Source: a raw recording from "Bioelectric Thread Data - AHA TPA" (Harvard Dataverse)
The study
The authors make fibrin threads seeded with human iPSC-derived cardiomyocytes (GCaMP6f line), meant to carry excitation between pieces of heart tissue. This dataset tests delivering them as sutures into one isolated, Langendorff-perfused healthy rat heart, which received three sutures in turn.

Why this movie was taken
It is one of several trials on that heart before any suture (inferred from the log), so no human cells or GCaMP should be present. It shows the left ventricle, stained with voltage dyes RH237 and di-4-ANEPPS (just added). No stimuli are on the trigger channel. Four panels show one field: raw fluorescence in grey at left, change at right (black-purple-orange-pale yellow). Top: 580 nm emission, dF/F 0-2.5%, largely motion. Bottom: 520 nm, dF/F 0-5.5%, where di-4-ANEPPS is inferred to brighten on depolarisation; not calcium. Camera order is inferred. There are 409 frames of 5 ms (averaged from 1 ms frames), 0-2.04 s, the whole recording; µm per pixel unknown. Change is relative to a running 0.4 s baseline, lightly smoothed, damped in dim areas. Motion is uncorrected: flicker at edges and texture can be movement, and glow beside tissue scattered light. Use of a contraction blocker is not recorded.

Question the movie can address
Does fluorescence in either channel change over time in the unpaced heart, where and with what timing, and can any change be told apart from movement?

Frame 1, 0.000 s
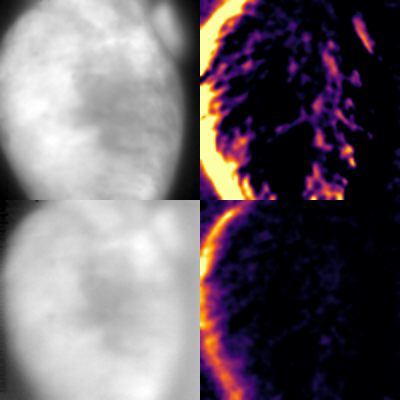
This is the left ventricle of an isolated rat heart, kept alive by perfusate driven backward through the aorta into the coronary arteries. Normally the sinus node starts each beat; the Purkinje network spreads it, and gap junctions carry it between myocytes. Sodium current depolarises each membrane within a millisecond or so, then calcium entry and release drive contraction, which lags the voltage by several milliseconds and outlasts the upstroke. The membrane-bound dyes should report the voltage step, with di-4-ANEPPS inferred to brighten at 520 nm. Without pacing or sutures, this trial asks what the heart does by itself and whether an electrical signal can be separated from movement, a baseline for later grafts.

At this instant the ventricle shows displacement rather than clear excitation. One lateral margin rises strongly in both channels while the opposite margin does not, as expected if the wall sits further toward that side than its average position. Inside the outline, the 580 nm signal breaks into streaks and branches, probably surface texture or coronary vessels shifting, whereas the 520 nm signal is nearly absent across the wall. The ventricle is therefore probably between depolarisations and moving or mispositioned, perhaps relaxing or filling, but one frame cannot fix the phase.

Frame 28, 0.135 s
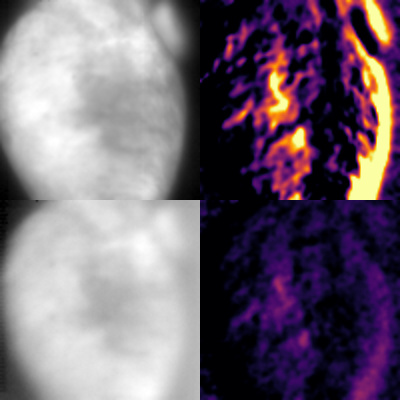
The heart has fired its own beat, atrium first. The small lobe beside the ventricular base, probably the left atrial appendage, brightens at 520 nm at 0.015-0.020 s while the ventricle stays dark. At 0.080 s, about 60-65 ms later, the central-to-lower wall on the appendage side depolarises. The centre and base follow by 0.085 s and the opposite flank by 0.090 s. That delay fits atrial excitation held up in the AV node, then spread rapidly by the Purkinje network and gap junctions. The appendage-side wall peaks near 3% and the flank near 4.4%, so their contrast is partly optical, probably dye loading or tissue absorption, and not only timing.

Most of this signal is gone by 0.110 s, consistent with the short rat action potential, in which transient outward potassium current drives early repolarisation. Movement behaves differently: the whole heart slides toward the appendage from the start until about 0.120 s, so this ventricular contraction cannot have begun it. A small shift of the wall away from the base starts within about 10 ms of activation and is complete by about 0.115 s; that is a better candidate for contraction. The faint 520 nm remainder follows the 580 nm texture, so it is probably motion.

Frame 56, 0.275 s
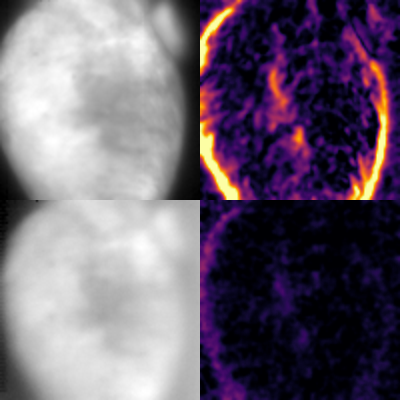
The ventricle stays repolarised through this interval, and its mechanical beat has to be read from small movements. The wall is dark at 520 nm in every frame from 0.180 s, so no second excitation occurs. The heart slides away from the appendage between 0.120 and 0.210 s, then reverses slightly until about 0.265 s. Both margins travel together and their separation stays constant to about 0.1%, so this is sway of the whole heart, and margins that are bright on both sides need not mean a wider ventricle. The running baseline can brighten both. In other unpaced recordings of this heart the sway lasts about 0.37 s per cycle while beats come every 0.27-0.31 s, so it need not track contraction.

The appendage may be a better mechanical sign: its 580 nm brightness climbs slowly to a peak near 0.190 s, about 105 ms after ventricular activation, then falls. The contracting ventricle probably pulls or tilts it and then lets go as SERCA and sodium-calcium exchange lower calcium. The central texture disappears by 0.205 s and returns weakly in the same places by 0.275 s with a faint 520 nm copy, so that residue is motion.

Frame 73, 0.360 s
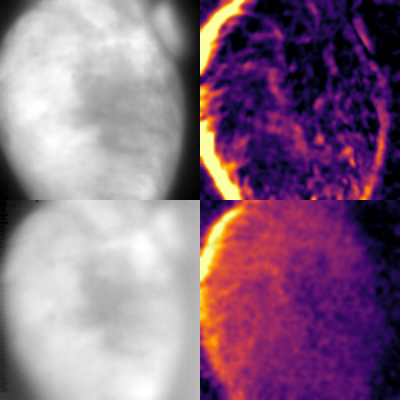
The atrium fires again and the ventricle follows with its second spontaneous beat, whose spread is visible. The appendage flashes at 520 nm at 0.280 s, 260 ms after its first flash, and is dark again by 0.290 s. The ventricular wall stays dark to 0.340 s. By 0.345 s, about 65 ms after the atrium, the central wall and the appendage-side half have depolarised; by 0.350 s the signal has reached the opposite flank and base, and at 0.360 s it is fading throughout. The flank therefore trails by only about 5 ms. So broad an early region suggests Purkinje-fed breakthrough, with gap-junction spread to the rest. The same AV delay as in the first beat supports conduction from the atrium, though the sinus node is not in view.

The interval of about 263 ms gives roughly 228 beats per minute, plausible for an isolated rat heart.

On the appendage side the 580 nm signal also rises by about 0.4% in the very frame in which 520 nm jumps, too early for contraction, so the long-wavelength camera probably carries some voltage signal. The bright far edge mixes motion with voltage.

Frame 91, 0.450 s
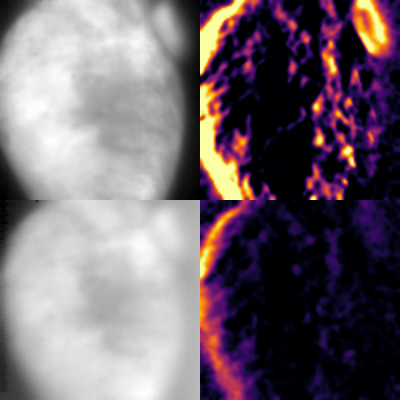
The ventricle repolarises and then contracts, so electrical and mechanical activity separate in time. The smooth 520 nm signal falls steeply between 0.360 and 0.375 s and is nearly gone by 0.405 s, consistent with fast potassium-driven repolarisation, though motion could hide a low, late tail. The wall has meanwhile shifted slightly away from the base, beginning within about 10 ms of activation and ending by about 0.375 s, as after the first beat. That timing fits calcium release and crossbridge recruitment during and just after the brief action potential.

A slower sideways slide away from the appendage also continues to about 0.440 s and strengthens the 580 nm texture, with only a faint 520 nm copy. Both margins move together, so this is the whole heart swaying and it cannot by itself show how long the wall stays contracted.

The appendage brightens gradually at 580 nm toward 0.450 s, over tens of milliseconds, again about 100 ms after ventricular activation. Its atrial flash at 0.280 s lasted no more than about 10 ms, so this slow change is movement, probably the ventricle pulling on it, and not another atrial beat.

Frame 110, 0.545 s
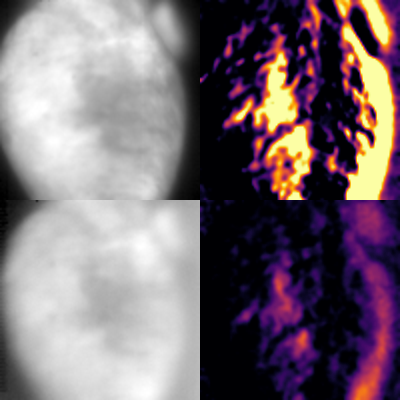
The atrium starts the next cycle while the ventricle is electrically silent. At 0.545 s the appendage brightens diffusely at 520 nm to nearly 2%, having been near baseline at 0.540 s, while its 580 nm brightness hardly changes. That points to atrial depolarisation, 265 ms after the atrial flash at 0.280 s, so the atrial rhythm matches the ventricular one. If conduction holds, the ventricle should follow after the same AV delay of about 65 ms.

The ventricle has probably relaxed. The appendage's slow 580 nm brightening peaks at 0.455 s, 110 ms after ventricular activation, and then subsides as though the pull on it were released, probably as calcium is removed and crossbridges detach.

The larger movement is the whole heart swinging back toward the appendage from about 0.440 to 0.540 s. The margin away from the appendage loses its bright rim as the appendage-side margin gains one, with no change in their separation. The near-stillness at 0.545 s is the turning point of this swing, so it does not prove a mechanical pause. The central patches build with the swing and have the same shape in both channels, so they are motion; no smooth wall-wide 520 nm signal appears.

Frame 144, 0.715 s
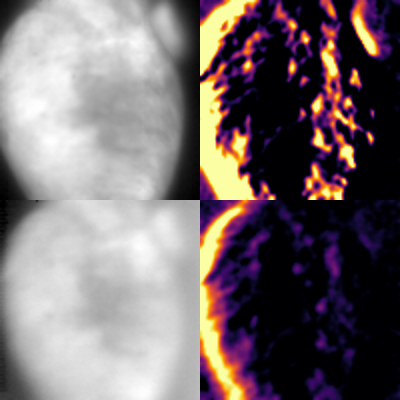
The ventricle fires its third beat about 65 ms after the atrial flash at 0.545 s, the same delay as in the first two beats, so one-to-one AV conduction is well supported. The wall shows no smooth 520 nm signal at 0.600 s. By 0.610 s the central and appendage-side wall has depolarised, and by 0.615-0.620 s the flank and base have too; at 0.630 s the signal is already fading, and it is almost gone by 0.660 s. The interval from the second beat is about 265 ms. The appendage-side wall leads again, favouring a fixed Purkinje-fed entry.

The whole heart has been swinging away from the appendage since 0.540 s, and covers part of that course before the ventricle depolarises. Ventricular contraction therefore did not start this movement; atrial contraction or free sway of the suspended heart might. The small shift away from the base comes at about 0.615-0.630 s, just after activation, and is the more direct sign of contraction.

The swing then carries on to its far point near 0.710 s, replacing the central texture with new streaks. The steady streaks at 0.715 s mark this turning point, so they say little about how long crossbridges stay active.

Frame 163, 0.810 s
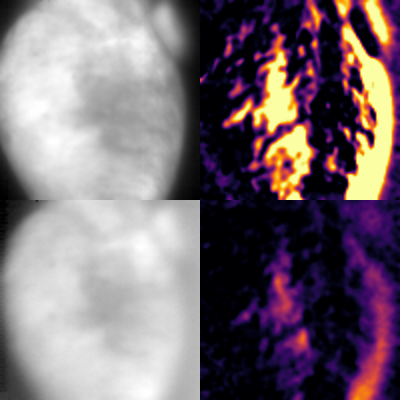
The ventricle is electrically silent after its third beat, and the atrium begins a fourth. At 0.810 s the appendage gains a diffuse 520 nm glow, absent at 0.795 s, while its shape at 580 nm barely changes. Atrial depolarisation is likely: it comes about 265 ms after the flash at 0.545 s, as that one followed the flash at 0.280 s. The atrium is therefore beating once per ventricular cycle.

The ventricle probably relaxes meanwhile. The appendage's slow 580 nm brightening peaks near 0.725 s, about 115 ms after ventricular activation, and then falls, as it did after the first two beats. Release of the ventricle's pull, as calcium is removed and crossbridges detach, would explain this.

The sideways movement is less informative. The heart swings back toward the appendage from 0.710 s, fastest around 0.760 s, and slows by 0.810 s like a smooth oscillation. Both margins are bright at 0.760 s, but their separation does not change, so the ventricle is passing through its average position and not widening. The same central patches as after the second beat return in both channels, a repeatable product of heart position rather than voltage.

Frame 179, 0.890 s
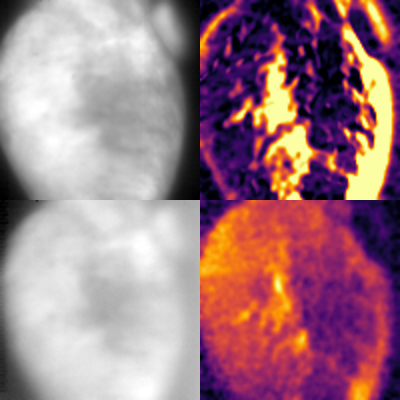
The ventricle fires its fourth beat about 65 ms after the atrium, the same AV delay as before. The appendage's diffuse 520 nm glow peaks at 0.815 s and is gone by 0.825-0.830 s; the wall then stays quiet through 0.870 s. At 0.875 s a faint, smooth signal appears in the central-to-lower wall on the appendage side. By 0.880 s the centre is depolarised, and by 0.885 s the flank and base are too. At 0.890 s the opposite flank is brightest and the first region dimmer, partly because it is repolarising and partly because its signal is smaller even at its own peak. This repeats the earlier order and supports a consistent Purkinje-fed breakthrough there.

The 580 nm signal over the first region rises by about 0.3% together with 520 nm at 0.875-0.880 s, before the wall begins its post-excitation shift away from the base, so it is probably voltage crosstalk. The fixed patches merely add to the 520 nm signal. The whole heart is not quite still: its sway turned near 0.835 s and was already carrying it away from the appendage, so the far margin's later brightening is not a clean marker of contraction. Atrial contraction or passive sway remains possible.

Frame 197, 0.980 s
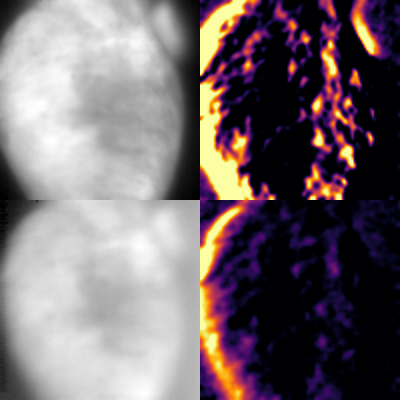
The ventricle repolarises from its fourth beat and passes into contraction, with electrical and mechanical phases overlapping only briefly. The smooth 520 nm signal falls sharply between 0.890 and 0.905 s and is nearly gone by 0.920 s, again fitting fast potassium-driven repolarisation. In the first-activated region the 580 nm rise fades along with it, as voltage crosstalk should; the fine 580 nm haze elsewhere lingers to about 0.935 s and is more likely movement.

The wall's small shift away from the base is complete by about 0.910 s, within 30 ms of activation, and probably reflects shortening as calcium recruits crossbridges. The larger sideways swing continues smoothly until about 0.985 s. Both margins are raised at 0.905-0.920 s as it passes mid-position, then the appendage-side rim vanishes by 0.950 s and streaks replace the resting patches. The pattern changes little from 0.965 to 0.980 s because the heart is near the end of its swing, so a held contraction cannot be read from it.

The appendage's bright edge switches from its outer side to its ventricular side without a diffuse 520 nm flash. The ventricle is therefore probably pulling it along.

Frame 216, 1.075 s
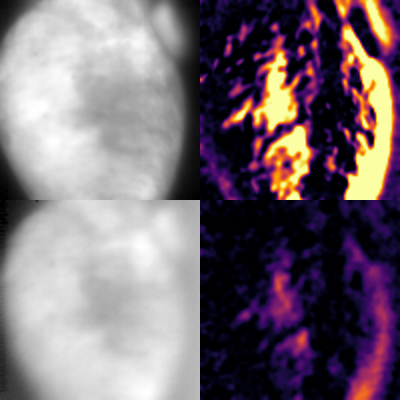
The ventricle shows no new electrical signal and probably relaxes from its fourth beat. The appendage's slow 580 nm brightening peaks near 0.990 s, about 110 ms after ventricular activation, then declines, as after each earlier beat. Calcium removal by SERCA and sodium-calcium exchange probably lets crossbridges detach and ends the pull on the appendage.

The whole heart begins to swing back toward the appendage from 0.985 s, and the appendage-side margin starts to rise at 1.010 s. Most of the swing is complete by 1.060 s. At 1.030 s the streaks have dispersed and the resting patches are only starting to form, as expected while the heart passes through an intermediate position. Both margins are bright then, which a running baseline produces during a sideways swing without any change in width. Recoil and refilling may contribute, but a swaying heart would look much the same, so the timing of relaxation should not be taken from this return alone.

The 520 nm patches grow in step with their 580 nm counterparts, again indicating motion. The next atrial flash would be due near 1.075-1.080 s; the appendage shows no diffuse 520 nm rise up to 1.075 s.

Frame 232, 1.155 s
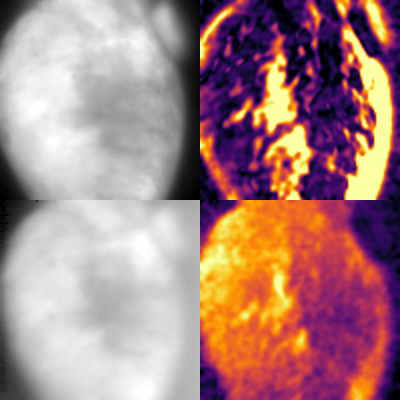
The atrium fires at 1.080 s and the ventricle follows with its fifth spontaneous beat, about 267 ms after the fourth (near 225 beats per minute). The appendage's diffuse 520 nm glow lasts about 10 ms, while the ventricular wall stays free of smooth signal through 1.140 s. At 1.145 s the central and appendage-side wall depolarises, 65 ms after the atrium; most of the wall is bright by 1.150 s and the opposite flank peaks at 1.155 s. The AV delay and the order of activation both match earlier beats, so conduction from the atrium and the same Purkinje-fed entry are probable.

The central patches keep their shape across the flash, so movement cannot explain the smooth rise. Over the first region the 580 nm signal rises by about 0.3% in the same frame as 520 nm, which favours voltage crosstalk over contraction.

The heart is not motionless beforehand. Its sway reaches the appendage side near 1.105 s and has reversed by about 40 ms before ventricular activation, so the far margin's faint rise at 1.140 s probably belongs to that slow swing. Ventricular contraction did not start it.

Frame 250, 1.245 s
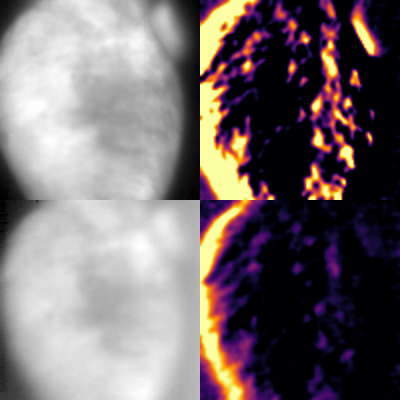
The ventricle repolarises from its fifth beat and contracts as its voltage falls. The smooth 520 nm signal collapses between 1.155 and 1.170 s and is only a faint haze by 1.185 s, fitting fast potassium-driven repolarisation. The wall's shift away from the base starts within 10 ms of activation and is complete by about 1.170 s, so force probably develops while the action potential is still fading, as released calcium reaches the crossbridges.

Most of the displacement that follows is sideways sway. The far margin broadens from 1.170 s, the appendage-side rim vanishes at 1.200-1.230 s and streaks replace the resting patches, as the whole heart moves without a change in the separation of its margins. Little changes by 1.245 s because the swing is reaching its end, so this does not show how long the contraction is held.

The 580 nm rise over the first region fades with the 520 nm signal, as crosstalk should. A diffuse 580 nm haze elsewhere persists to about 1.200 s and is probably movement and baseline.

The appendage's bright edge again switches to its ventricular side without a diffuse 520 nm flash, suggesting the contracting ventricle pulls it rather than a new atrial beat.

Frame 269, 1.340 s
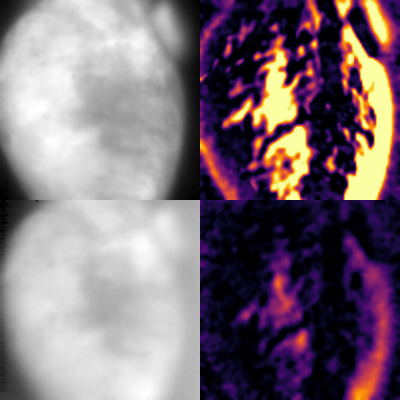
The ventricle probably relaxes from its fifth beat while its membrane stays at rest. The appendage's slow 580 nm brightening peaks near 1.255 s, 105 ms after ventricular activation, and then declines, at nearly the same delay as after every earlier beat. Probably SERCA and sodium-calcium exchange must first lower cytosolic calcium enough for crossbridges to detach and stop pulling on it. Voltage had largely returned by about 1.185 s, so if this reading is right, repolarisation alone does not set when the wall lets go.

The larger sideways return begins at about 1.250 s and runs smoothly to beyond 1.340 s. The appendage-side margin begins to rise faintly at 1.275 s, streaks fade between 1.290 and 1.325 s while the resting patches build in place, and the far rim is weak by 1.340 s. Because the whole heart sways as one body, this return cannot be timed as relaxation.

The weaker 520 nm patches grow in step with those at 580 nm, with no smooth wall-wide rise, so this is movement rather than excitation. The appendage's bright edge returns to its outer side. An atrial flash is due about now, but none has appeared by 1.340 s.

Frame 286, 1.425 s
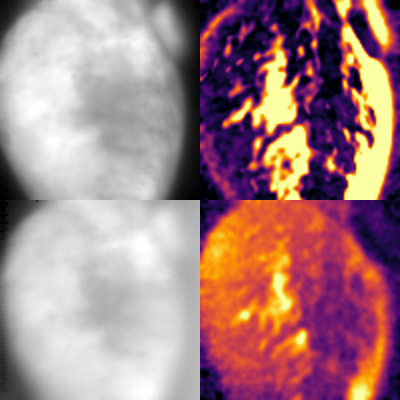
The atrium fires at 1.345-1.350 s and the ventricle follows with its sixth spontaneous beat, about 270 ms after the fifth. The appendage's diffuse 520 nm glow is confined to its lobe, while the ventricular wall shows only steady patches until 1.405 s. At 1.410 s, some 65 ms after atrial onset, a faint, diffuse rise appears in the central-to-lower wall on the appendage side, the region that led before. By 1.415 s the centre and appendage-side half are depolarised, and by 1.420 s so are the opposite flank and base. At 1.425 s the first region is comparatively dim, partly from early repolarisation and partly because its signal is weaker throughout. The constant delay supports AV nodal conduction, and the recurring order favours a stable Purkinje-fed entry, with the fast transient outward potassium current shortening each local action potential.

The heart's sway turned near 1.375 s and has begun to carry it away from the appendage, but by a distance far too small and too uniform to make a wave that crosses the wall in 5-10 ms. The far margin's rise at 1.425 s adds this slow motion to the arriving voltage.

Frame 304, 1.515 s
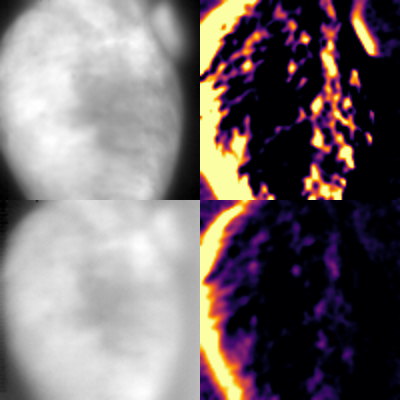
The ventricle repolarises from its sixth beat and contracts, in a sequence that now looks highly repeatable. The smooth 520 nm signal drops steeply by 1.440 s, leaves a weak haze at 1.455 s and is nearly gone by 1.470 s, in keeping with fast potassium-driven repolarisation. In rat hearts the outer wall carries the most transient outward current and has the shortest action potentials (PMC2862027). The wall's small shift away from the base starts about 10 ms after excitation and peaks near 1.450 s. Released calcium is probably binding troponin and recruiting crossbridges as the membrane recovers. A shift locked in this way to every flash argues against complete uncoupling by a contraction blocker, though partial block remains possible.

The much larger change at 1.470-1.500 s, when the resting patches give way to streaks, comes from the whole heart swinging away from the appendage, a movement that began before this beat. The pattern changes little by 1.515 s as the swing nears its end; this is not evidence of a held contraction.

The appendage's bright edge shifts to its ventricular side by 1.485 s without a diffuse 520 nm flash, again suggesting passive pulling.

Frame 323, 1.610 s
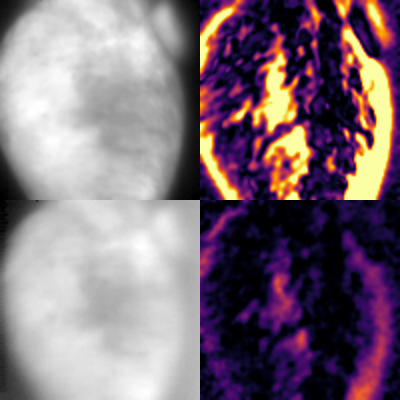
The ventricle probably releases its sixth contraction, with no new excitation of its wall. The appendage's slow 580 nm brightening peaks near 1.525 s, 110 ms after ventricular activation, then declines. That delay recurs from beat to beat within about 10 ms, suggesting that calcium handling and crossbridge detachment set a stable mechanical time course. In rat myocytes SERCA accounts for about 90% of calcium removal, with sodium-calcium exchange and the membrane calcium pump taking the rest (PMC4509554).

The heart's sideways swing turns at about the same time, at 1.525 s, and then runs back toward the appendage. The streaks dim together by 1.560 s as the appendage-side margin starts to rise; the return is fastest around 1.560-1.595 s, when the resting patches form, and slows by 1.610 s as the far rim thins. Its smooth turn, with both margins moving together, looks like sway rather than a hold followed by a sudden release.

Weak 520 nm copies of the same patches grow alongside, so this is movement. The appendage's bright edge moves back to its outer side. An atrial depolarisation is due now, and the lobe shows only the faintest diffuse 520 nm rise at 1.610 s.

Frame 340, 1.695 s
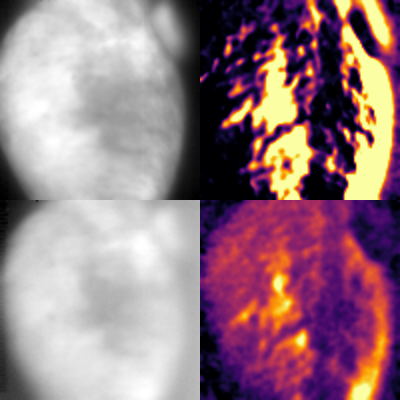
The atrium fires at 1.615 s and the ventricle follows with its seventh spontaneous beat, about 265 ms after the sixth, its wave caught in successive stages. The appendage's diffuse 520 nm glow is over by 1.625 s, and the ventricular wall shows no smooth signal through 1.675 s. By 1.680 s, about 65 ms after the atrium, the central wall and appendage-side half have depolarised, while the opposite flank is still dark and the base weak. By 1.685 s excitation has reached that flank and base, and by 1.695 s the whole wall is fading. The flank trails by only 5 ms or so. This repeats earlier beats, strengthening the case for AV conduction into a stable Purkinje-fed entry followed by gap-junction spread.

Voltage and movement separate unusually well here, because the heart's sway reaches its turning point near 1.675 s. The heart is almost still as the wave passes, the 580 nm texture barely changes, and the far margin stays dark at 580 nm even as 520 nm excitation arrives. Movement cannot explain this wave, and excitation does not need any preceding movement of the far margin. The weaker signal of the appendage-side wall, present even at its peak, exaggerates how early it seems to fade.

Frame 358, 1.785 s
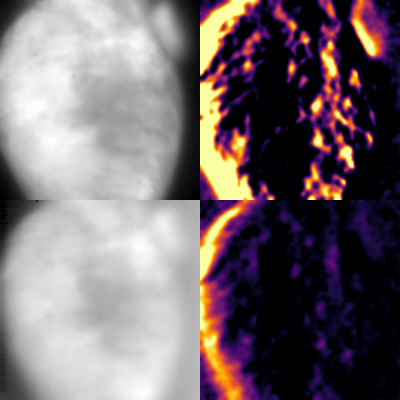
The ventricle repolarises from its seventh beat and contracts, with the lag between the two clear. The smooth 520 nm signal falls steeply by 1.710 s and is nearly gone by 1.725 s, leaving mostly motion patches, in line with rapid potassium-driven repolarisation. The wall's small shift away from the base began about 10 ms after activation and reaches its maximum near 1.710-1.715 s. Calcium release and crossbridge recruitment plausibly take that long.

The larger movement is the whole heart swinging away from the appendage. This time the swing reverses almost together with ventricular activation, whereas in the beats from the third to the sixth it had reversed 35-70 ms earlier. So the sway does not keep a fixed phase with excitation, which suits a suspended heart swaying at its own rate, perhaps pushed by each contraction. Most of the displacement comes at 1.740-1.770 s, when resting patches fade, streaks build and the appendage-side rim vanishes. By 1.785 s the swing is slowing, so a held contraction need not be invoked.

A fine 580 nm haze is clearest at 1.740-1.755 s, when voltage signal is almost absent and the heart is midway between positions. The similar late haze after earlier beats may therefore be largely a baseline effect rather than a low action-potential tail.

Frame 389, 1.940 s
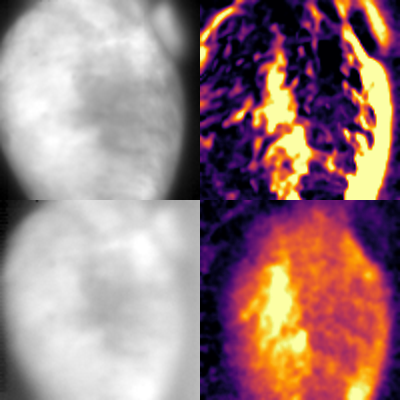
The atrium fires at 1.870 s and the ventricle follows with its eighth beat, caught partway through its spread. The appendage's diffuse 520 nm glow lasts about 10 ms. The ventricular wall stays dark until 1.935 s, about 65 ms later, when a faint signal appears in the lower wall on the appendage side. By 1.940 s the central wall and appendage-side half have depolarised, while the opposite flank is still mostly dark. The interval from the seventh beat is about 258 ms (roughly 233 beats per minute), slightly shorter because the atrium fired slightly early. The brightest central areas are the resting motion patches with voltage added on top, so they do not mark an earlier or stronger action potential.

Before this, the ventricle probably relaxes: the appendage's slow 580 nm brightening peaks near 1.795 s, 115 ms after activation, and declines. The whole heart ends its swing at 1.800 s and sways back toward the appendage, now more slowly, still moving as the ventricle fires. A fine 580 nm haze appears mid-swing at 1.835-1.860 s without a matching 520 nm signal, supporting a movement or baseline origin for the earlier haze.

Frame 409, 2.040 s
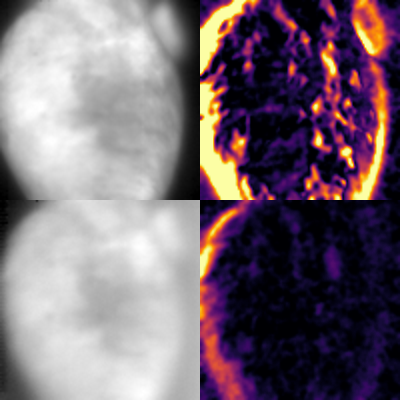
The ventricle completes its eighth activation, repolarises and moves into contraction as the recording ends. By 1.945 s excitation has reached the flank and base away from the appendage, and by 1.955 s the signal is fading across the wall. It is a weak haze at 1.975 s and nearly gone by 1.990 s, consistent with fast potassium-driven repolarisation. The wall's shift away from the base peaks near 1.980 s, about 40 ms after activation, as calcium-activated crossbridges probably shorten the wall. The whole heart turns near 1.950 s and sways away from the appendage, so streaks replace the resting patches at 2.005-2.040 s. The appendage's edge switches sides without a diffuse 520 nm flash, as if pulled.

Eight ventricular beats, about 265 ms apart, show that this unpaced heart drives itself steadily near 226 beats per minute. Each follows a flash of the appendage by about 65 ms, so the rhythm is conducted one to one from the atria; the sinus node itself is out of view. Voltage appears as a brief, smooth 520 nm rise that crosses the wall in 5-10 ms. Movement follows edges and texture in both channels, and most of it is sway of the whole heart. Half the local signal is lost within about 15 ms, but motion hides any low, late tail.

